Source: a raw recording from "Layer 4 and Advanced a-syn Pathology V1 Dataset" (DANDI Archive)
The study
Alpha-synuclein preformed fibrils, which seed Lewy-like aggregates, were injected into mouse primary visual cortex (V1), and neuronal calcium was imaged there in vivo: layer 4 at 3-6 months after injection, and Thy1-jRGECO1a mice at an advanced stage, 11-13 months.

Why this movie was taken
It is one of many recordings collected to follow V1 activity, and was not picked for its content. It is a spontaneous run, not a visual stimulation run, in live Thy1-jRGECO1a mouse 1235, 12 months after injection; the file does not say whether fibrils or control. Two-photon imaging of jRGECO1a, a red calcium indicator in excitatory neurons that brightens when they fire; it does not label aggregates. Left: fluorescence, fixed contrast. Right: same field, dF/F above each pixel's 30th percentile in this clip, black 0% to white +28%; fine speckle is noise, embossed edges are tissue motion. Clip 0-59.6 s, 150 frames, 0.4 s apart, each averaging 4 raw frames (10 Hz; raw 1967-2566 of 3000). Frames were rigidly aligned and smoothed in space and time, so brief events are blurred; bleaching is uncorrected. Scale and cortical depth not given; orientation may be rotated or mirrored.

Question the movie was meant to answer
Does fluorescence change during this spontaneous run and, if so, where, when and how synchronously across the field?

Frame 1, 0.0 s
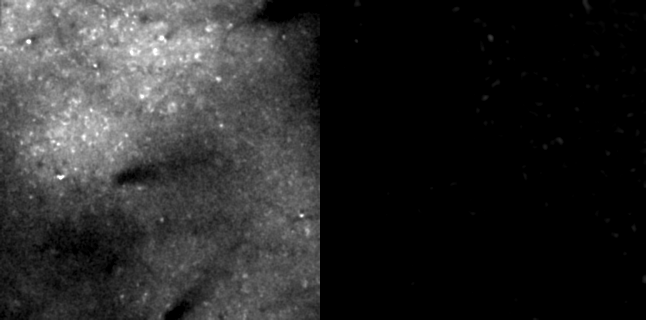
The excitatory neurons of this V1 patch are in a quiet moment as the run opens: field fluorescence is about 6% below its own 30th-percentile level, so dF/F shows black almost everywhere, with only faint, scattered specks that are mostly at noise level and no group of cells rising together.

The tissue is a dense mesh of dendrites and axons (neuropil) with small cell bodies set in it, a few showing as rings because the indicator carries a nuclear export signal and is kept out of the nucleus (PMC6181368). Dark elongated gaps are probably blood vessels or the shadows of vessels above. Neuropil is brighter in one part of the field, which could reflect expression, depth or optical access as easily as activity. The brightest compact spots may be neurites cut end-on or jRGECO1a held in lysosomes, where it stays fluorescent but does not respond to calcium (PMC4846379); they do not mark alpha-synuclein.

When a neuron fires, calcium enters through voltage-gated channels, binds jRGECO1a and brightens it, then is cleared, and the signal halves in about 0.4 s in mouse V1 (PMC4846379). Without a visual stimulus, cortical activity is driven by recurrent circuits, thalamic input and arousal, so neuropil often rises and falls with the local population. The run asks whether that happens here, and how synchronously. With treatment unknown, nothing can yet be attributed to fibrils.

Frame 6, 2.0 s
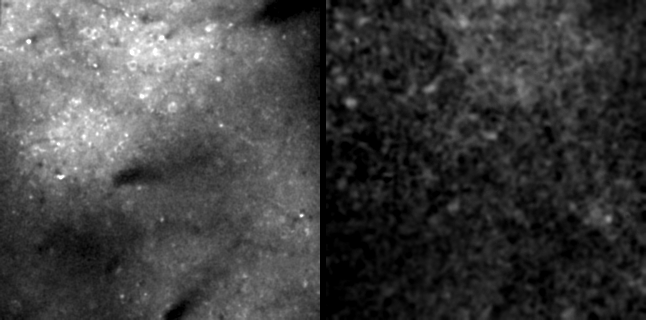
The local excitatory population is probably beginning a shared bout of activity: by 2.0 s a low dF/F rise has spread through the neuropil over most of the field. It is strongest in the neuropil beside the large dark gap at the field's edge and weaker in the dim tissue on the opposite side. A fainter rise at 0.4-0.8 s had sunk back by 1.2-1.6 s, so the new one is larger than the recent flicker but rests on a single time point.

Neuropil pools calcium from many dendrites and axons, so a diffuse rise would fit shared synaptic input or weak firing by many cells, perhaps with a change in arousal. A few compact spots rise above it, one already visible at 1.2 s; they may be single somata or neurites, but no cell body fires strongly. The tissue also shifts at 2.0 s, and a small focus change could supply part of the brightening, so the next frames must show whether it lasts.

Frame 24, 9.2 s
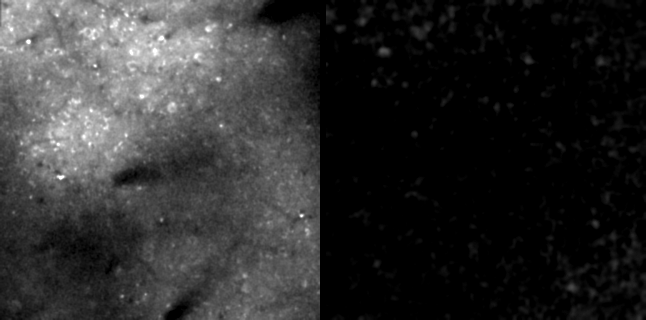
The local excitatory population waxes and wanes in three bouts rather than entering one sustained state. The rise seen at 2.0 s peaks field-wide at 2.4-2.8 s, about 8% above baseline, is weaker by 3.2 s and is almost gone at 5.6 s. A second rise peaks at 6.4 s, strongest in the bright, cell-rich neuropil, and is back at baseline by 7.6 s. A third peaks at 8.4 s, at about 6% and spread over the whole field, and has collapsed by 9.2 s. Shared input or recurrent drive that comes and goes over seconds would explain this. The static bright spots, probably largely indicator that does not respond to calcium, keep nearly constant contrast while the neuropil swings, so a change of light or a general loss of focus is a poor explanation.

Compact structures are less uniform. One in the cell-rich area flares three times, at 4.0-4.4, 6.8-7.2 and 8.4 s, the first while most neuropil is low, and a ring-shaped soma is raised at 5.6 and 6.8 s. One in the dimmer tissue peaks at 3.6 s as the neuropil around it is falling, and another there is raised only with the third bout, from 8.0 to 8.8 s. Individual cells thus seem to join different episodes, with only loose synchrony.

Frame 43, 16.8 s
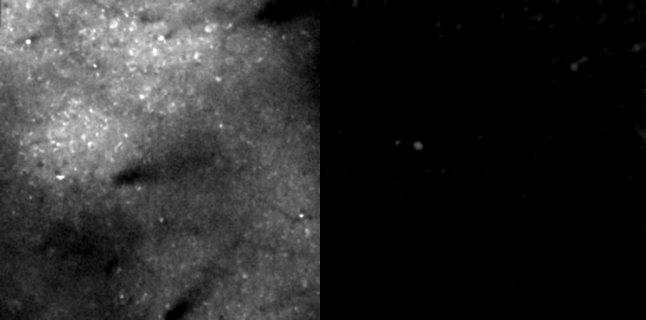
The local population drops into a quiet state, broken by one weak bout that passes from one side of the field to the other. At 9.6 s fluorescence is about 7% below baseline everywhere. At 10.4-10.8 s calcium rises mainly in the dimmer half of the field, with several soma-sized spots above it, while most of the cell-rich neuropil stays below baseline. By 11.6 s a fainter rise is spread widely, and at 12.0-12.4 s the balance has reversed, with the cell-rich side raised by 3-4% as the far dim corner falls below baseline. By 12.8 s only scattered spots in the cell-rich area remain, and at 15.2-15.6 s almost everything is silent. The neuropil therefore does not always rise as one. Local recurrent drive or input reaching different patches at different times could explain this, though slight tilting of the tissue through focus could also brighten first one side and then the other.

One compact structure in the bright, cell-rich patch is raised at 10.4 s, faint at 15.6 s and stays up from 16.0 to 16.8 s, while the neuropil around it is quiet. It is probably a soma or neurite firing independently. A short, elongated structure near the dark gap at the field's edge, perhaps a neurite, also brightens at 16.8 s.

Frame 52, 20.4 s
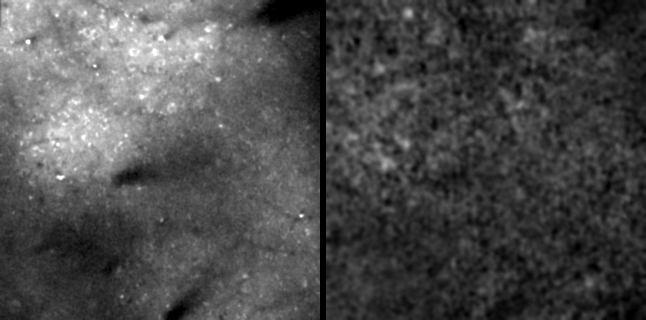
The local population leaves its quiet state in two closely spaced bouts. In the first, neuropil calcium rises mainly on the side of the field with the large dark gap (17.6 s), spreads widely by 18.0-18.4 s, then by 19.2 s survives mostly in the cell-rich neuropil on the other side. This offset could mean that input or recurrent drive reaches neighbouring patches at different times; a tissue tilt remains possible, and one pass does not establish a travelling wave.

Soma-sized structures join selectively. Two in the cell-rich area and one across the field are raised at 18.0 and 18.4 s, so distant cells are probably firing together. The strongest lies beside, but is distinct from, the structure active at 16.8 s, which does not visibly join.

After a weak trough, the neuropil rises almost everywhere at 20.4 s, most in the bright patch. The strongest 18.4 s structure is raised again, alongside a neighbour already faintly up at 20.0 s, suggesting partly overlapping membership between bouts.

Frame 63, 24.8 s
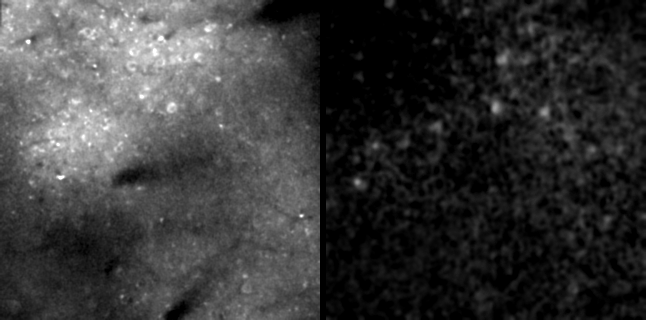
The local population carries the bout that began at 20.4 s to a field-wide peak, then breaks into small groups of cells active in turn. Neuropil calcium is highest at 20.8-21.2 s, nearly 10% above baseline, and two adjacent compact structures in the dimmer tissue brighten strongly at 21.2 s; they are fading by 22.0 s. Activity then concentrates in the cell-rich area: a small cluster at 22.0-22.4 s, a structure near the central dark gap peaking at 22.4 s, and one in the bright patch at 22.8-23.2 s. This last is the structure that was strongest at 18.4 s and raised again at 20.4 s, so the same cell or neurite probably takes part repeatedly. From 23.6 to 24.0 s several soma-sized structures and the neuropil around them rise together while the rest of the field declines, which probably reflects local recurrent drive or shared input to that patch.

By 24.8 s neuropil is near baseline, but a ring-shaped soma, raised since 23.2 s, stays bright, consistent with repeated firing that outlasts its neighbours' activity. Drift in focus would explain these staggered cellular rises poorly. Synchrony is thus strongest within small groups.

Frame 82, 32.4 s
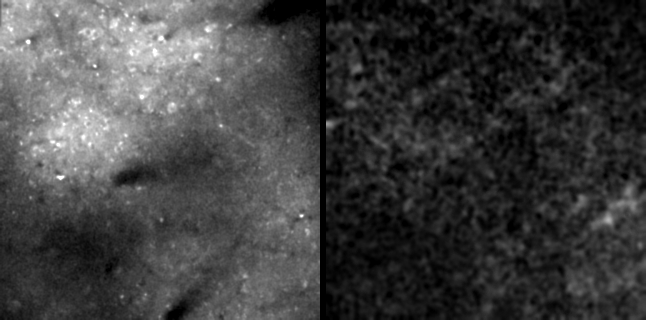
The active group shifts from cell to cell, a selective burst follows, and then the whole field swings from a broad bout into its deepest trough so far. At 26.0 s the ring-shaped soma from 24.8 s is fading as a small cluster rises across the cell-rich tissue. By 27.2 s that soma is silent, but several other soma-sized structures are strongly raised with some neuropil around them, while most of the field stays quiet apart from the far dim corner. Shared local input or recurrent excitation would explain so selective a burst. It has ended by 28.4 s.

Neuropil then rises broadly at 29.2-29.6 s, by about 4% and most in the cell-rich and gap-side tissue. One structure in the dimmer tissue is already up at 28.8 s, and others peak at 29.6 and 30.4 s, the last as the neuropil is falling. At 30.8-31.2 s fluorescence is about 9% below baseline everywhere, even in the dim tissue. The static bright spots keep almost the same overall contrast, so this is not a loss of light, and a change of focus is unlikely; it is more probably a shared pause in neuropil activity, like those at 9.6 and 15.6 s but slightly deeper. Neuropil rises again by 32.4 s, most in the dim corner, with an elongated brightening beside a thin dark line, perhaps a neurite or tissue along a small vessel.

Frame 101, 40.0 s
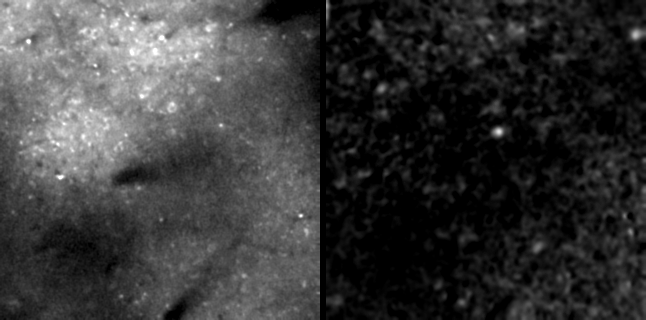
The local population produces two more brief, field-wide bouts separated by a deep trough, with different cells standing out in each. After the 32.4 s brightening fades (33.6 s), neuropil rises broadly at 34.8 s with three compact structures strongly raised in the cell-rich area. All this has largely gone by 36.0 s, and by 37.6 s most of the field lies at or below baseline. At 38.8 s neuropil rises again, most between the cell-rich area and the large dark gap, but the earlier three do not visibly return. Shared input recruiting different subsets would explain this; slight tissue movement at 38.8-40.0 s may add to the broad component.

One compact structure above the central gap is decoupled from the neuropil: faint in the 37.6 s trough, raised at 38.8 s and strongest at 40.0 s, when its surroundings are quiet. It is probably a soma or neurite firing on its own schedule, since focus drift would hardly brighten it alone. Another, beside the large gap, peaks at 38.8 s and is fading at 40.0 s.

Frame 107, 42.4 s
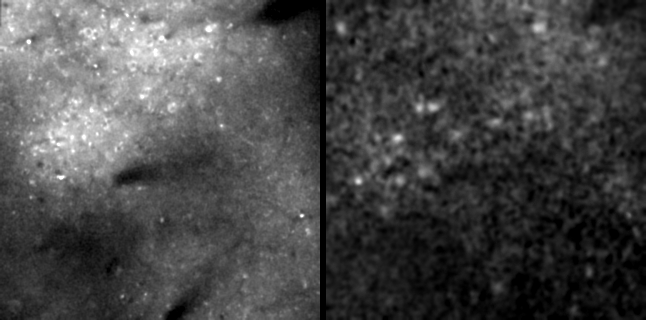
The local population starts another bout, this time carried mainly by the cell-rich half of the field and sustained through a changing set of cells. The decoupled structure above the central gap fades over 40.4-40.8 s, probably as calcium is cleared. Neuropil then begins to rise in the cell-rich area at 40.8 s and is broadly raised by 41.2 s, most in the bright patch, and it is still up at 42.4 s.

Within this plateau, one compact structure above the bright patch stays raised from 41.2 s, and a close neighbour joins it clearly by 42.0 s. Another, nearer the central gap, is strong at 41.2-41.6 s but gone by 42.4 s, while one inside the patch appears at 42.0 s and strengthens. Recurrent excitation passing activity among cells under shared drive would explain this turnover.

The far dim corner does the opposite, faintly raised at 40.4 s and then near baseline. Tissue tilt could produce that seesaw, and sharper fine detail by 42.4 s suggests a small focus shift, but neither readily explains the staggered cells.

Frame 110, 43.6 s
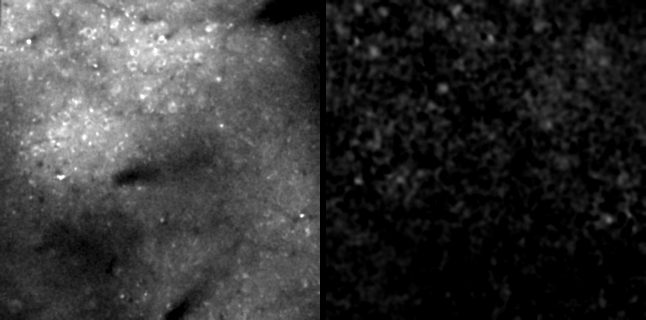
The local population ends its bout quickly, and the cells that carried it drop out before the neuropil does. By 42.8 s the close pair above the bright patch has faded strongly and the structure inside the patch is no longer distinct. Neuropil calcium is still up, with its strongest part now toward the large dark gap, where other soma-sized structures are raised. The dim half also rises slightly then, which weakens the seesaw I suggested. The neuropil weakens at 43.2 s and is near baseline by 43.6 s, probably because shared drive stopped and calcium was cleared; a small focus change could add to so broad a fall.

Individual cells do not follow one clock. A structure at the edge of the bright patch stays raised until 43.2 s, then is faint. Another in the cell-rich area appears at 43.2 s and stands out at 43.6 s as its surroundings go quiet, so it is probably firing independently. One across the field appears at 43.2 s and is already fading.

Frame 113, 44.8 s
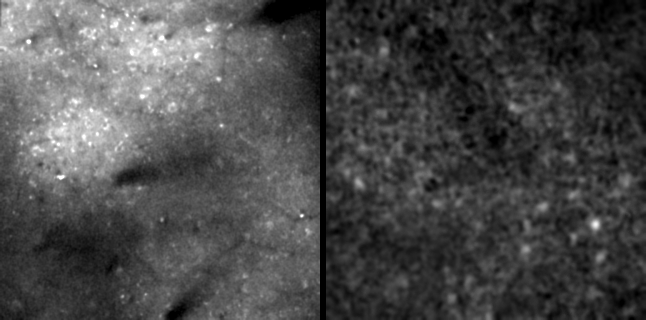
The local population goes from near silence into a new broad bout within about a second, and this time the firing cells that stand out are mostly in the dimmer half. At 44.0 s that half is at baseline and only the cell-rich side keeps a trace of calcium; the independent structure seen there at 43.6 s is still faintly raised, then lost by 44.4 s. Neuropil rises diffusely at 44.4 s and further at 44.8 s, to nearly 6%, most in the dimmer half and even in the far dim corner, while a band running from the cell-rich tissue past the central gap stays low.

One soma-sized structure in the dimmer tissue is faint at 44.4 s and the brightest by 44.8 s, with several weaker ones around it. Shared input recruiting a different subset would explain this. Thin dark lines, probably vessels, stand out more as the neuropil around them brightens, but the static bright spots are no sharper than at 44.0 s, so a focus shift is not needed to explain the diffuse rise and would hardly explain so strong a rise in one structure.

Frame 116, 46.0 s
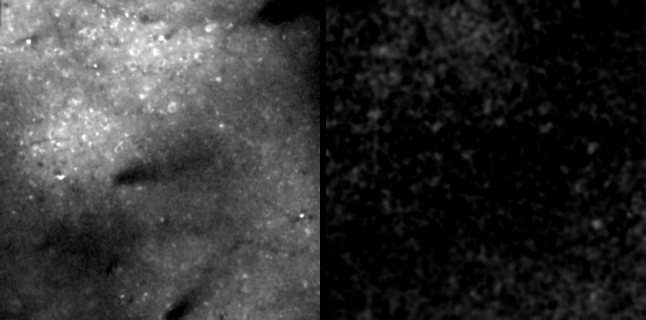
The local population ends this bout within about a second, and one cell outlasts the rest. Neuropil calcium is slightly lower at 45.2 s, drops sharply by 45.6 s and is at or below baseline over most of the field by 46.0 s. Only weak traces remain, mainly in the cell-rich tissue farthest from the central gap and faintly along the edge of the dim half. Loss of shared drive followed by calcium clearance would explain this; the static bright spots change little, so a change of focus is unlikely to be the main cause.

The brightest soma-sized structure in the dimmer tissue stays strong through 45.6 s, when the neuropil around it is already quiet, and is faint by 46.0 s. Its weaker neighbours mostly fade by 45.2 s. It probably fired more, or for longer, than they did, and its persistence through the broad fall strengthens the view that its rise was neural rather than a focus effect.

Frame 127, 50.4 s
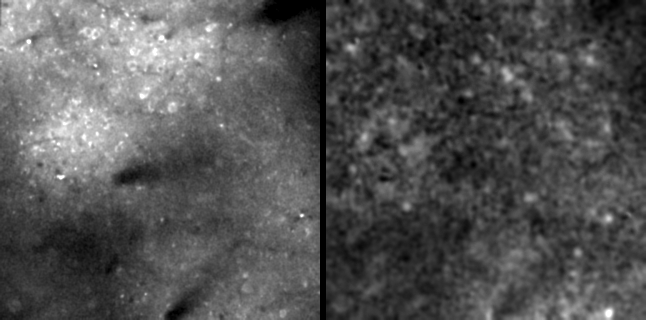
The local population passes through a weak bout, falls nearly silent, then starts a much stronger one. Neuropil calcium rises first in the cell-rich area (46.8 s) and is spread thinly over the whole field by 47.2-47.6 s, with a few compact structures raised in the dimmer half. As it sinks at 48.0 s, a small cluster of soma-sized structures brightens at the edge of the cell-rich area facing the large dark gap. The cluster has faded by 48.8 s, so this was probably a brief, local co-activation rather than a focus effect.

At 49.6 s little remains except in the dimmer corner. Neuropil climbs from 50.0 s and by 50.4 s is up about 8% over the field and more than 11% in that corner, with compact structures bright in both halves. One in the dimmer tissue was already faint at 49.6 s, so a local start is possible. Embossed edges at 50.4 s show slight tissue movement, which may add a little, but the static bright spots end the rise at their usual contrast, so most of the diffuse rise is probably neural.

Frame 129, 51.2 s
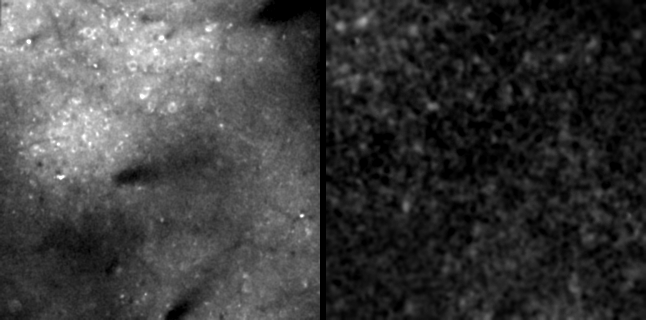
The local population lets the strong bout subside within about 0.8 s but does not fall silent. Neuropil calcium drops from about 8% above baseline at 50.4 s to about 6% at 50.8 s and 3% at 51.2 s, and it remains slightly raised over most of the field, most in the dimmer half and in the far cell-rich corner. Earlier bouts fell to baseline or below at this speed, so shared drive has probably weakened here rather than stopped. Calcium clearance takes a few tenths of a second, which fits the pace of the fall.

The compact structures drop out at different times. The two brightest in the dimmer half have lost most of their signal by 50.8 s, whereas one just beyond the bright patch, toward the dim tissue, is strongest then and faint at 51.2 s. A small pair in the far cell-rich corner stands out only at 51.2 s, as the rest goes quieter. These are probably cells firing late or independently, since a uniform focus change would not stagger them.

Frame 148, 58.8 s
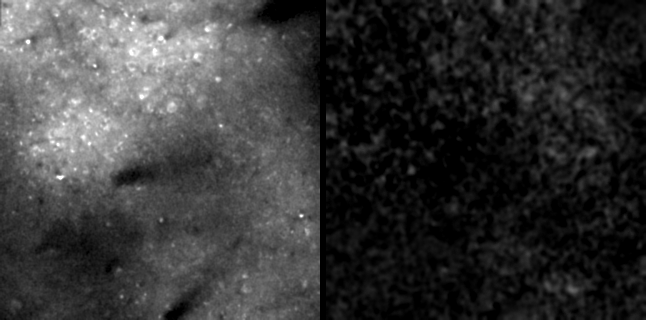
The local population goes through three more bouts, each smaller than the last strong one, in which the active side of the field changes and individual cells stand out. Neuropil rises again from 51.6 s and peaks at 52.8 s, about 6.5% above baseline and most in the dimmer half. By 53.6-54.0 s the side toward the large dark gap is near or below baseline while the far cell-rich corner and much of the dimmer half stay raised, and at 55.2 s, in the second bout (4%), the tissue around the central gap and toward the large gap is high and the cell-rich corner low. The third bout, at 56.8-57.2 s, is again strongest toward the large gap. Drive reaching different patches could explain this, but bands along the central gap at 55.2 s suggest movement, so tilt may contribute.

The ring-shaped soma that stayed bright at 24.8 s rises again at 52.4 s, peaks at 53.6 s as neighbouring neuropil falls, and remains faintly up through 57.6 s. One member of the late-firing corner pair peaks at 51.6-52.0 s and again at 56.4-56.8 s, so it probably fires repeatedly. At 57.6 s four widely separated structures are bright over falling neuropil, and all are lost by 58.8 s. Such sparse, distant firing fits cellular activity better than focus drift; whether shared input links these cells remains unclear.

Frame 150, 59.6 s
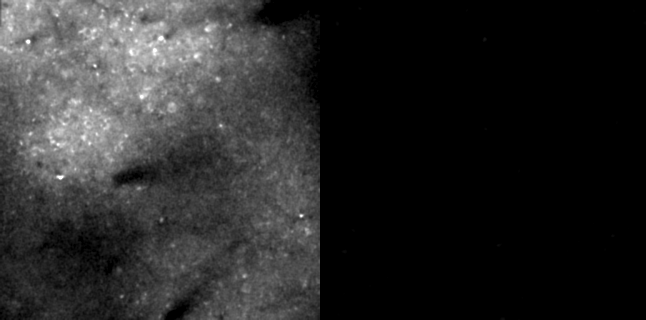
The local population finishes winding down, and its signal then drops into another field-wide trough as the clip ends. At 58.8 s the neuropil keeps a weak calcium signal, mostly between the cell-rich area and the side with the large dark gap. By 59.2 s only faint traces remain there, and no soma-sized structure stands out, which fits fading drive and calcium clearance.

By 59.6 s fluorescence is about 8% below baseline everywhere, which is why even the noise specks vanish. The baseline is a low percentile and not a floor, and the field fell as far at 9.6, 15.6 and 31.2 s, so this could be one more shared pause. The last frame is grainier because it has fewer neighbours to be averaged with, which by itself makes ring-shaped somata less distinct. A focus shift cannot be excluded from one final frame, and whether the drop lasts is unknown.

Across the run, then, activity does change: broad neuropil rises and pauses recur every few seconds, while the clearest cellular events involve small groups with loose synchrony. No fibril effect can be inferred.

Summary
Excitatory V1 neurons take up calcium when they fire, which brightens jRGECO1a. Neuropil pools this signal from many dendrites and axons, while somata report single cells. In this mouse, spontaneous activity came in brief, recurring bouts rather than one sustained state. Field fluorescence swung between about 9% below and 10% above baseline, with broad rises peaking near 2.4-2.8, 6.4, 8.4, 18.4, 20.8-21.2, 29.2, 34.8, 38.8, 42.8, 44.8, 47.2, 50.4, 52.8, 55.2 and 57.2 s, and the deepest troughs at 9.6, 15.6, 31.2 and 59.6 s. Shared input, recurrent excitation or arousal could drive these swings. The troughs are probably pauses in activity rather than changes in light or focus, because static bright spots, probably largely indicator that does not respond to calcium, kept nearly constant contrast while the neuropil fell; the last frame alone is uncertain. Within and between bouts, small sets of soma-sized structures brightened: a selective burst in the cell-rich area at 27.2 s, staggered cells at 41-42.8 s, and one cell in the dimmer tissue that outlasted its bout at 45.6 s. Four scattered structures were bright over falling neuropil at 57.6 s.

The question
The movie largely answers this. Fluorescence changes diffusely in neuropil and focally in soma-sized structures, in both the cell-rich and the dimmer half. Neuropil synchrony is high: one shared time course accounts for about 85% of the variance between patches of the field, though some bouts were lopsided (10.4-10.8 s in the dimmer half, 12.0-12.4 and 42.4 s in the cell-rich half). In other mouse V1 recordings neuropil is also coherent over at least 200 µm, more so under light anaesthesia (PMC5519560). Cellular synchrony is looser: compact events were more frequent when neuropil was high, but small groups rose together while other cells started late or persisted. Slight movement, clearest near 39-40 s, and possible tilt still limit how finely the spatial differences can be read, and smoothing hides sub-second order. Similar swings occur in spontaneous runs from two other mice of the dataset, also of undisclosed treatment, so no fibril effect can be judged.

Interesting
1. Successive bouts recruited different subsets, yet the same structures came back. The three prominent at 34.8 s did not return at 38.8 s, but one of them had been in the 27.2 s burst and fired again at 41.2-42.4 s, and one in the bright patch was active at 18.4, 20.4 and 22.8 s. Over half of the strongest local events lay at sites that flared again at another time, against about 15% expected at displaced sites. This could mean that common drive meets a limited pool of active neurons in changing combinations. Confidence is moderate, since residual movement of bright structures could add to recurrence. Extracting somata with neuropil subtraction over all 3000 raw frames would test which combinations repeat above chance.

2. Some cells seemed decoupled from their neuropil, such as the one above the central gap, strongest at 39.6-40.0 s, and the ring-shaped soma that outlasted its neighbours from 23.2 to 26 s and again around 53.6 s. They may be weakly coupled "soloist" neurons, as described in macaque V1 (PMC13171287), or burst-prone cells. Confidence is moderate for the decoupling and low for the cause. Population-coupling analysis, or targeted electrical recording, would test it.

3. Neuropil favoured one half of the field and then the other within about 1.5 s (10.8 and 12.4 s), perhaps because drive reaches neighbouring patches separately. Confidence is low, since side-to-side differences partly tracked the sharpness of static spots, as tissue tilt would make them do. Multi-plane imaging with a calcium-insensitive reference, plus pupil and running records, would separate movement, arousal and local drive.

